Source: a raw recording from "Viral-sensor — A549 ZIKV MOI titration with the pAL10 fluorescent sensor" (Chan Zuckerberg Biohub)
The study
Live A549 human lung adenocarcinoma cells carrying the fluorescent Zika-virus sensor pAL10 were filmed on a Dragonfly confocal. One uninfected well (03) and wells given Zika virus at MOI 5 (04), 1 (05) and 0.2 (06) were recorded, 16 fields each, as part of a viral-sensor timelapse effort.

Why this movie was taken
It is one field of the uninfected control well, for comparison with the infected wells. Left: GFP sensor fluorescence (white). Right: label-free phase of the same field, one plane. From general knowledge, not the record, such sensors are anchored in the endoplasmic reticulum and move into the nucleus once cut by the viral protease. 100 frames, 30 min apart, 0 to 49.5 h after the first frame; time since infection in the series is not recorded. 0.412 µm per pixel; no scale bar or clock is visible. Fluorescence is a projection that may miss part of the cell depth, shown at fixed contrast with gamma 0.7; bright parts may saturate. Bleaching, drift and focus are uncorrected. Fields of one well may overlap. The movie was not chosen for its content and may be uneventful.

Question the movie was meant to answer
Without added virus, where is the sensor signal in the cells, and do its location or brightness, or the cells themselves, change over about two days?

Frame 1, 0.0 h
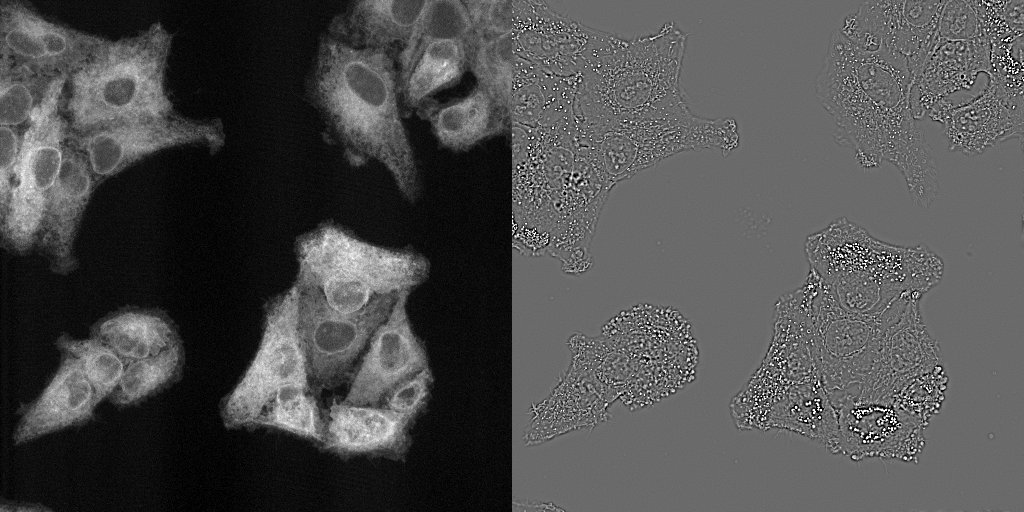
These A549 cells, human lung adenocarcinoma epithelium, carry a GFP sensor for Zika virus. From general knowledge rather than this record, such sensors are tethered to the endoplasmic reticulum, the membrane on which Zika translates and processes its polyprotein; the viral protease cuts the tether and the freed GFP enters the nucleus. No virus was added here, so the well tests whether the sensor stays put for two days while cells crawl, divide and age.

At the start the sensor looks uncut. It fills a fine, mottled cytoplasmic network that thins toward the cell edges and rims each nucleus, as expected for ER continuous with the outer nuclear envelope, while the nuclear interiors are darker. The faint haze inside nuclei could be membrane above and below them in the projection, or a little free GFP. Neighbouring cells differ in brightness, probably through unequal expression and cell thickness.

The cells sit in small epithelial islands with open substrate between them. Marginal cells extend broad, tapered protrusions into that space, which suggests they are spread and motile. Phase shows many cytoplasmic granules, densest beside some nuclei, probably lipid droplets or other vesicles. No cell is clearly rounded for mitosis, and none is obviously dying.

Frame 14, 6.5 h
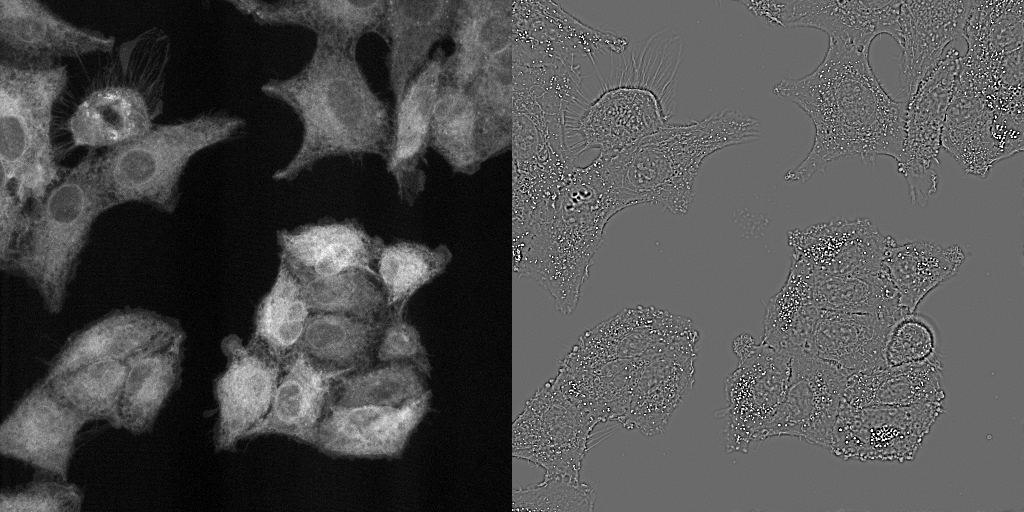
The uninfected cells are proliferating. In the large island, three neighbours (the bright upper cell, the bright left-hand cell and the dim central one) each gave way to two smaller cells between 3.0 and 4.5 h. The compact daughters then flattened and closed the gaps between them by 6.5 h. Such near-synchrony may mean recent common descent, or chance.

At 6.5 h another cell, in the upper-left cluster, has rounded, still tied to the substrate by retraction fibres along its old outline. Its sensor surrounds a dark central band, probably ER excluded from metaphase chromosomes after the nuclear envelope broke down. A cell at the island's right side has also balled up, probably entering mitosis.

Daughters inherit the sensor at roughly parental brightness, and reticular cytoplasm and nuclear rims return, arguing against wholesale cleavage. Some bright daughters' nuclei look less dark than before; overlying ER in these thicker cells could explain that, though a little free GFP trapped as nuclei reform is possible.

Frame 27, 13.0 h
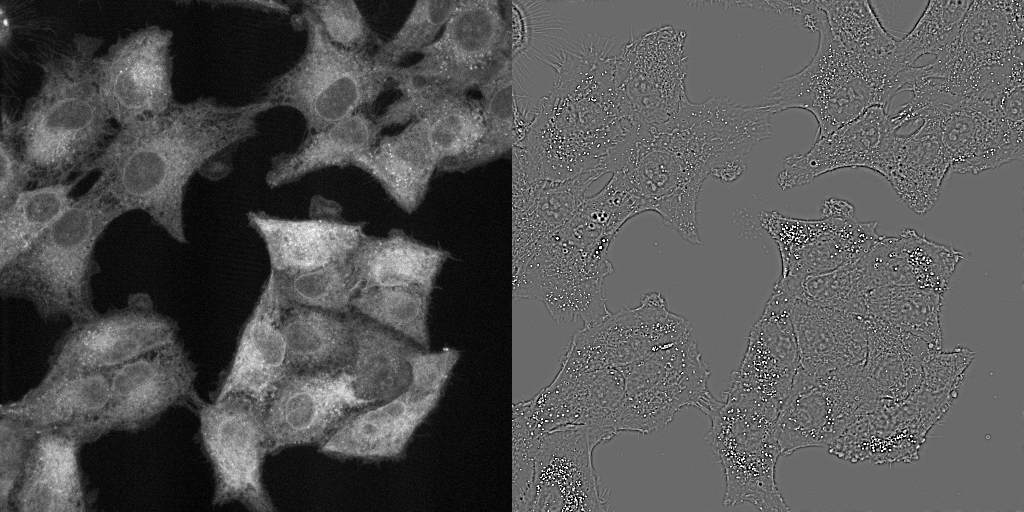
The uninfected cells keep completing mitosis, and their islands are beginning to join. The rounded upper-left cell is two compact cells by 7.0 h, one already with a rimmed nucleus; by 8.0 h both nuclei are dark and rimmed, so the envelope re-forms and the ER spreads around it within about half an hour to an hour and a half. This weakens the earlier idea that free GFP is trapped at division. The balled-up cell at the large island's edge is also two by 7.0 h, and its daughters flatten and wedge between neighbours. The spread left-hand cell of the upper-right cluster is a refractile two-lobed body amid radiating retraction fibres at 8.0 h, and two spread cells occupy its place from 8.5 h. A new rounded cell with retraction fibres, in the upper-left corner at 13.0 h, is probably entering mitosis.

Marginal cells crawl into open substrate: the upper-left star-shaped cell reaches the upper-right cluster by about 11 h, and the two lower islands meet from about 8.0–8.5 h.

The sensor remains reticular, with no sustained nuclear filling. Some cells gather it beside an indented nucleus, probably dense ER near the cell centre. Fine juxtanuclear specks also appear, perhaps sensor being degraded in lysosomes, though no marker tests this.

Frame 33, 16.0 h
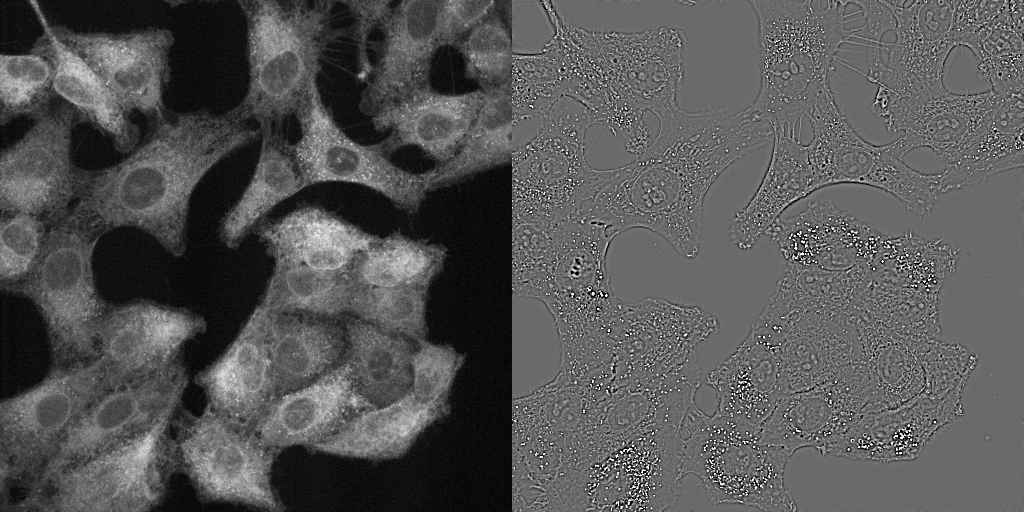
The uninfected cells keep crawling, remodelling their contacts and probably dividing. The two lower cells of the upper-right cluster pull away from their neighbours. They stretch around a smooth, concave free edge, which suggests actomyosin tension held between anchored ends. The left one pushes a ruffling lamella toward the large island, conspicuous at 15.5 h and narrowed by 16.0 h. The island's pointed corner near that tip is drawn in by 15.0 h; contact inhibition could explain this, but so could simple retraction.

A bright, spindle-shaped cell enters at the upper left, trailing a thin tail and leading with a small lamella by 15.5 h. It and a compact bright neighbour may be daughters of the earlier rounded cell, though the field edge hides the division. Another cell, at the upper right, rounds with a dark centre at 14.5 h, consistent with mitosis, and is no longer round by 15.0 h.

The sensor stays reticular and nuclear-rimming. The spindle cell's brighter nucleus still has a distinct rim, so overlying ER in a thick cell is likelier than cleavage.

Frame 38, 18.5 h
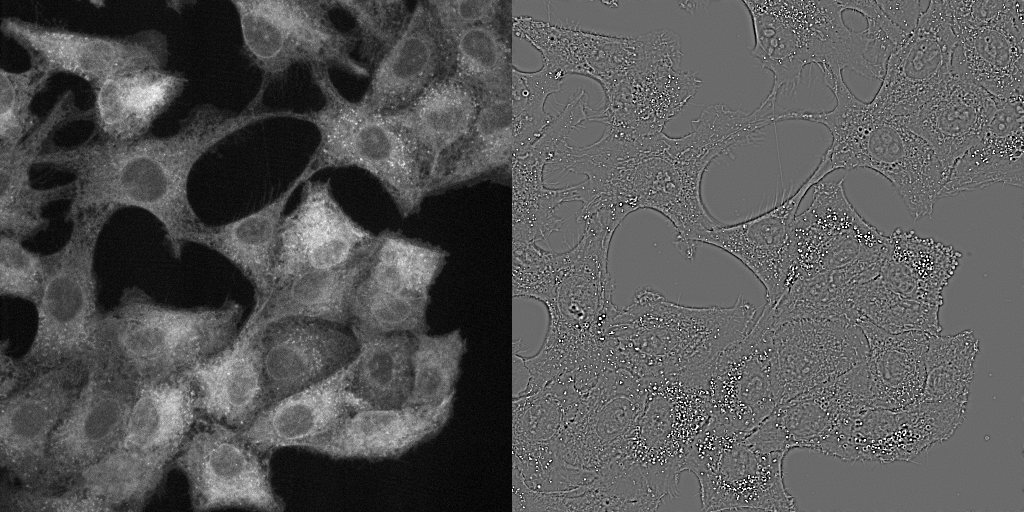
The cells are exchanging contacts and knitting the islands together. The left-hand cell of the upper-right cluster advances with a ruffling tip at 16.5 h and, by 17.0 h, touches both the star-shaped cell and the large island. It trails a tail that thins to a fine thread by 18.0 h and only a faint trace at 18.5 h, suggesting slow rear release after rapid front attachment. It ruffles back toward its former right-hand neighbour at 17.5 h and joins it by 18.0 h, closing a ring around bare substrate. The ring's smooth margin fits cortical tension between anchored contacts. If contact inhibition drew in the island's corner earlier, it did not prevent stable joining.

The spindle-shaped cell has drawn in its tail, then turns rightward after 17.0 h, its nucleus at the rear and dense ER ahead. Gaps meanwhile open between the star-shaped cell and its left neighbours, so adhesion is lost as well as gained.

The sensor remains reticular, with nuclear rims and darker nuclei even in moving cells; no mitosis is evident.

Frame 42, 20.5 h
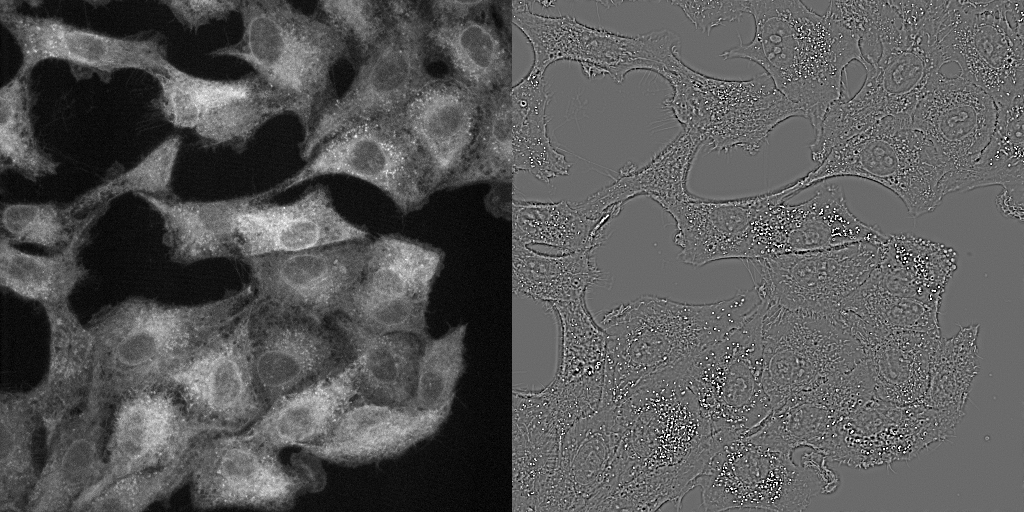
The star-shaped cell gives up its bridging role and divides. By 19.0 h its left arms have withdrawn, leaving fibres on the substrate. By 19.5 h it is a taut arch with no distinct nucleus. By 20.0 h, phase shows two adjacent refractile spheres amid radiating fibres in its place. By 20.5 h two new spread bodies occupy those two positions: a triangular fan, with no nucleus resolved yet, and a dim cell pressed against the underside of the formerly spindle-shaped cell. This fits mitotic rounding, division and respreading of both daughters within about an hour, rather than death or detachment. The sensor shows only one small sphere clearly at 20.0 h, perhaps because the projection misses tall cells and the other borders a bright neighbour.

The ring of contacts therefore breaks open, and neighbours re-bridge the gap. The left-hand neighbour's arm meets the island's corner by 20.0 h, and at 20.5 h the fan joins this bridge. The formerly spindle-shaped cell ruffles rightward and joins the upper-right cluster.

Other spread cells keep reticular sensor and darker nuclei.

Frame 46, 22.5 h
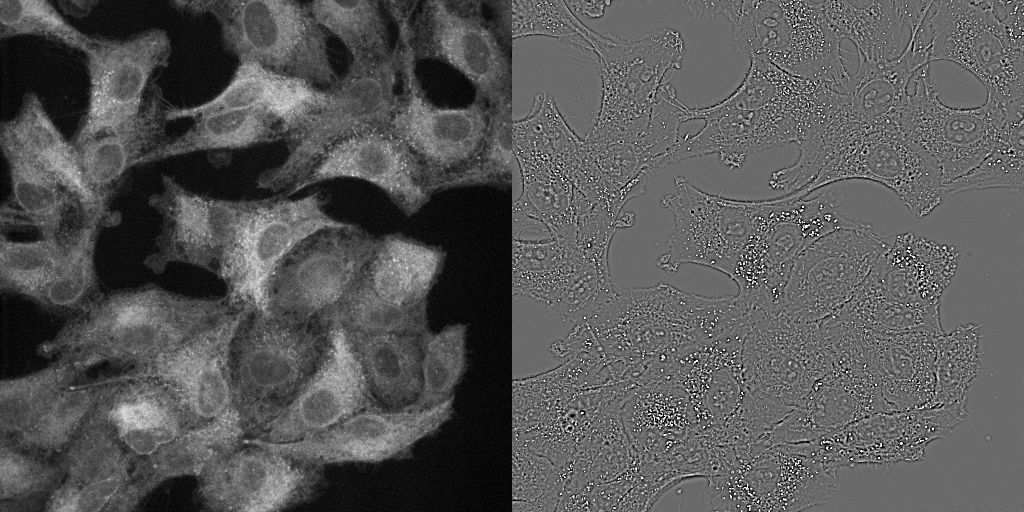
The cells are breaking tense bridges and rebuilding them elsewhere. By 21.0 h the large island's left corner has snapped back, leaving parallel retraction fibres where its adhesions held. It sends a ruffling tip down-left by 21.5 h, ruffles upward at 22.0 h, then spreads a broader front, so its polarity is still unsettled. Meanwhile the elongated upper-left cell turns downward and, from 22.0 h, joins the bridging cell and its right-hand neighbours.

The star-shaped cell's two daughters mature. The triangular fan carries a nucleus by 21.0 h, sharply rimmed by 21.5 h, and its sister, under the bright formerly spindle-shaped cell, shows a rimmed nucleus by 21.5–22.0 h. Each respreads in a different direction, so one division supplies cells to both sides of the gap.

In the lower left, a bright cell loses its nuclear rim by 21.0 h, its sensor surrounding an irregular dark centre, as in mitosis. By 22.0 h two small rimmed nuclei flank its place, one of them lobed; these are probably the daughters, with their envelopes re-formed within about an hour.

Elsewhere the sensor stays reticular, without sustained nuclear filling.

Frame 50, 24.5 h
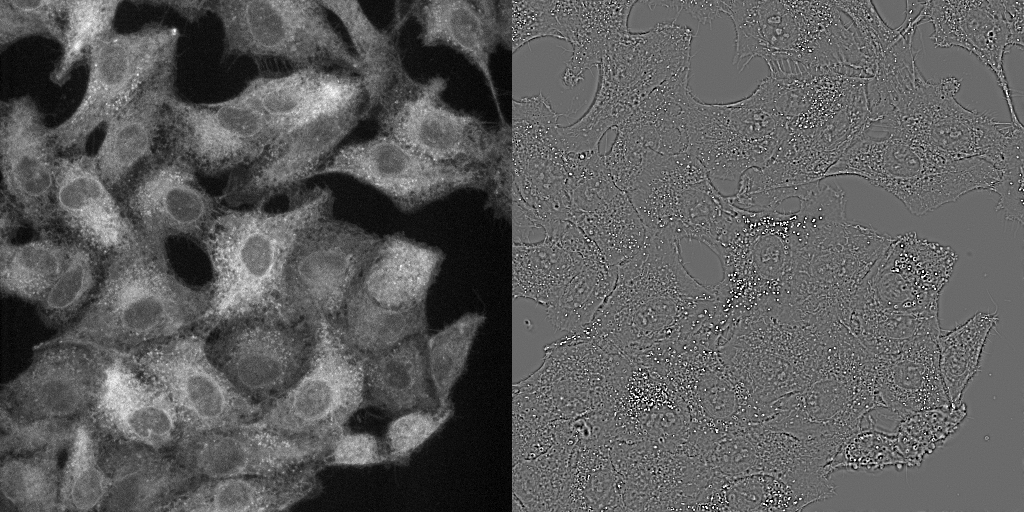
The large island merges with the cells to its left, while an edge cell divides. The island's corner cell, whose polarity was unsettled, commits leftward and touches those neighbours by 23.0 h. The cell below it extends a lamella upward from 23.0 h; a last ruffle is visible in the shrinking gap at 24.0 h, and that part is sealed by 24.5 h. A smooth oval hole remains, its edge probably held taut by contractile actin. Meanwhile the upper-right ring opens, leaving a cell with a long, thin tail.

The island's lower-right marginal cell is still spread at 23.5 h, a refractile two-lobed body at 24.0 h, and two compact, partly flattened daughters at 24.5 h. Rounding, cleavage and early respreading therefore fit within about an hour here, the same tempo as the star-shaped cell's division at 20.0 h.

In spread cells the sensor still rims darker nuclei, with no evidence of wholesale cleavage.

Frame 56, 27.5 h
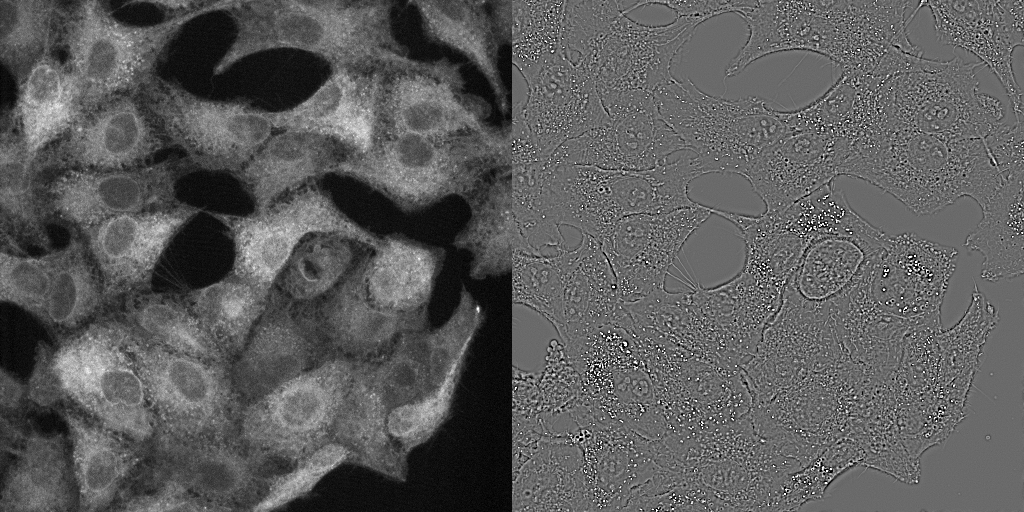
The uninfected cells keep dividing, and neighbours repair the gaps that mitosis opens. The cell below the oval hole is still spread at 25.5 h. At 26.0 h it is a ball whose sensor surrounds a dark irregular centre, probably metaphase chromosomes excluding ER. Two daughters lie there at 26.5 h and flatten by 27.5 h. As the mother rounds, it gives up substrate and the hole widens. The bright cell to its left pushes a ruffling tip into the space at 26.0 h, reaching the strand above by 27.0 h and probably helping to keep two smooth-edged holes apart.

The dim cell right of the hole rounds with a dark centre at 27.5 h, and a lower-left cell, spherical at 27.0 h, becomes a granular, lobed body, probably dividing.

At the lower-right margin, the daughters from 24.5 h spread and separate, and a neighbour's lamella advances between them from about 26.0 h.

Interphase cells retain reticular sensor and rimmed, darker nuclei despite these divisions, again arguing against wholesale cleavage.

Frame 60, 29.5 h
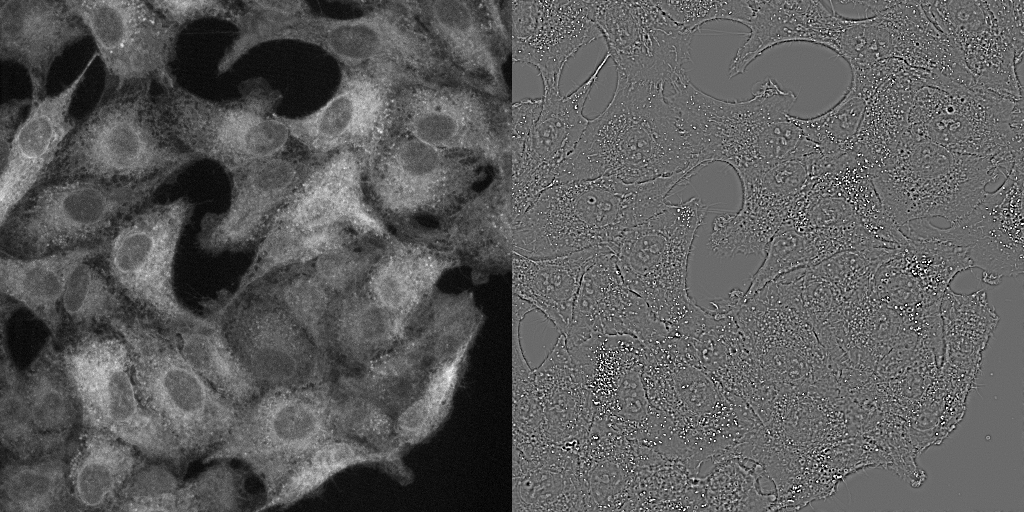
The uninfected cells lose a stretched bridge, and neighbours then explore the opening. The strand between the two central holes parts by 28.0 h, leaving a thin fibre, and the holes merge. The bright left-hand cell keeps a pointed tip there, so its support of the strand was only brief. As the bright cell opposite draws back, the dim cell above it extends downward from 28.5 h and ends in a broad ruffling lamella at 29.5 h, probably Arp2/3-driven actin growth at a newly freed edge. Another ruffle enters the upper hole at 29.5 h. Meanwhile a dim cell advances from the right and nearly fills the gap below the upper-right cluster.

The rounded dim cell becomes two spheres by 28.0 h, and its daughters flatten among their neighbours over the next hour or so. A cell at the bottom balls up at 29.0 h and is no longer round at 29.5 h, probably having divided.

Sensor stays reticular and nuclear-rimming through this reshaping, without sustained nuclear filling.

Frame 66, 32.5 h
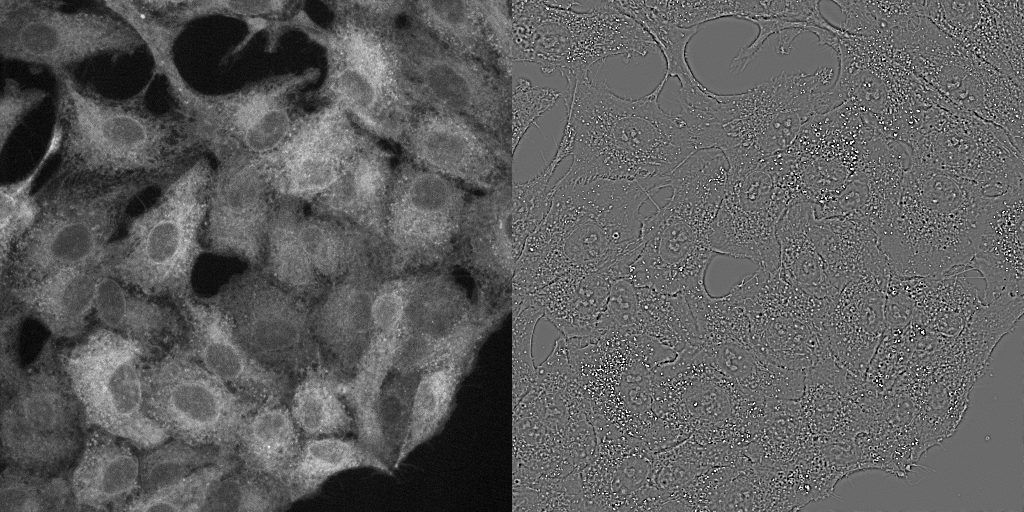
The cells now close the central gap by bridging it into pieces and then shrinking each one. The bright left-hand cell pushes its tip upward as the dim cell's lamella advances to meet it. By 31.0 h their contact splits the opening into a slit, a small upper pocket and a larger lower hole. The upper pocket is almost gone by 32.0 h, while the lower hole shrinks more slowly behind a smooth margin, probably by crawling plus edge contraction. At the lower-right notch, neighbours join by 32.0 h, leaving a small enclosed gap.

A bottom cell, spread at 30.5 h, is round with a dark centre at 31.0 h and two cells at 31.5 h. Rimmed nuclei are visible by 32.0 h, so ER and envelope recover within about an hour of the dark-centred stage. The gap beside the mother is nearly closed by 32.0 h and gone by 32.5 h.

The spindle cell at the left moves away on a lengthening tail, which bulges and shortens from 32.0 h, suggesting delayed rear release. The sensor stays reticular, without nuclear filling.

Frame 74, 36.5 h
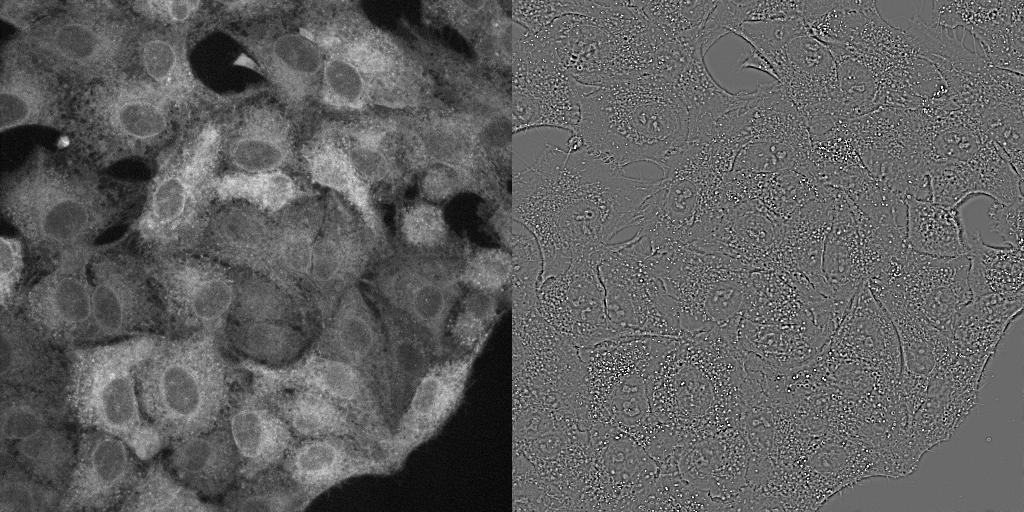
The uninfected cells divide repeatedly within a nearly closed sheet, and neighbours take up the space. The bright cell above the central hole is still spread at 33.0 h. By 34.0 h it is an oval body amid retraction fibres, its sensor streaked, probably ER pushed between chromosomes and spindle. Two separate spheres follow at 34.5 h. The lower one respreads first, and by 36.0 h both are wedged among neighbours, so daughters can part within a cell sheet. Their intense sensor probably reflects compact ER; a faint nuclear rim shows in the lower one by 36.5 h.

A dim cell below the hole rounds at 34.5 h and appears lobed at 35.0 h. A right-hand cell, spread at 35.0 h, gives two rounded bodies at 36.0 h, opening a gap.

The central hole narrows to a slit and is sealed by 36.0 h despite the nearby division. The left-hand spindle cell's tail collapses into a sensor-filled bead at a neighbour's edge, perhaps a severed remnant rather than clean rear release. Spread cells keep rimmed nuclei, without nuclear filling.

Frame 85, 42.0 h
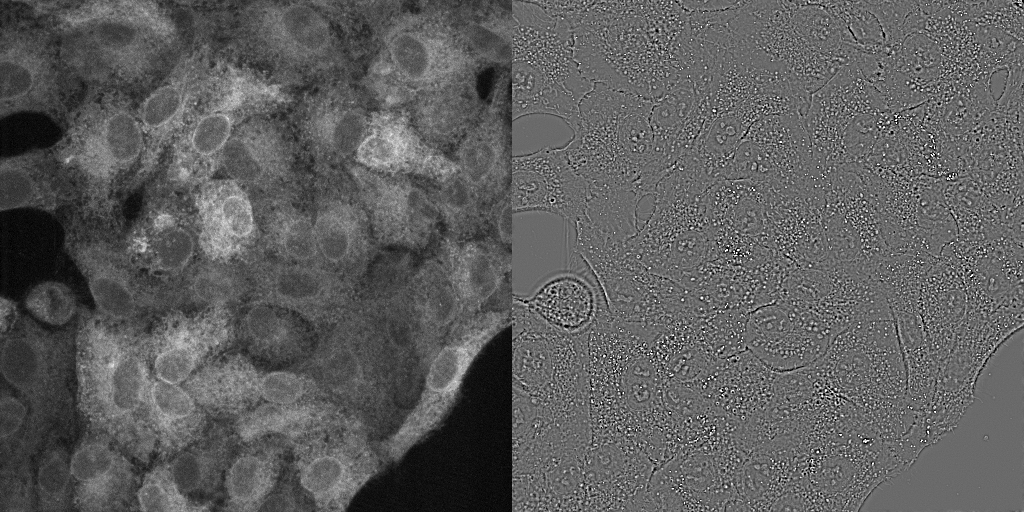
The uninfected cells continue dividing while the sheet seals its remaining holes. The bright lower-left cell is spread at 36.5 h and a lobed, refractile body by 37.5 h, exposing substrate crossed by fine fibres. Two daughters lie there by 38.0 h, the gap is covered by 38.5 h, and both nuclei are rimmed by 40.0 h. The upper central hole shrinks steadily, from about 410 µm² at 36.5 h to nothing by 39.5 h, but the outer lower-right margin barely advances, perhaps held by the long, taut cell along it.

At the left, one of two adjacent cells balls up between 41.0 and 42.0 h. Its sensor surrounds a dark irregular centre, suggesting mitosis, and the neighbouring hole enlarges. The bead left by the spindle cell drops out of view at 40.0–41.0 h, but a similar bright speck sits at the same hole's edge from 41.5 h. The remnant was therefore more probably hidden from the projection than resorbed, though a new fragment is possible.

One cell near the centre suddenly carries bright juxtanuclear clumps at 42.0 h, absent half an hour earlier. Lysosomal accumulation, ER aggregation or engulfed debris could explain them. Its nucleus stays rimmed and darker, so this does not resemble cleavage.

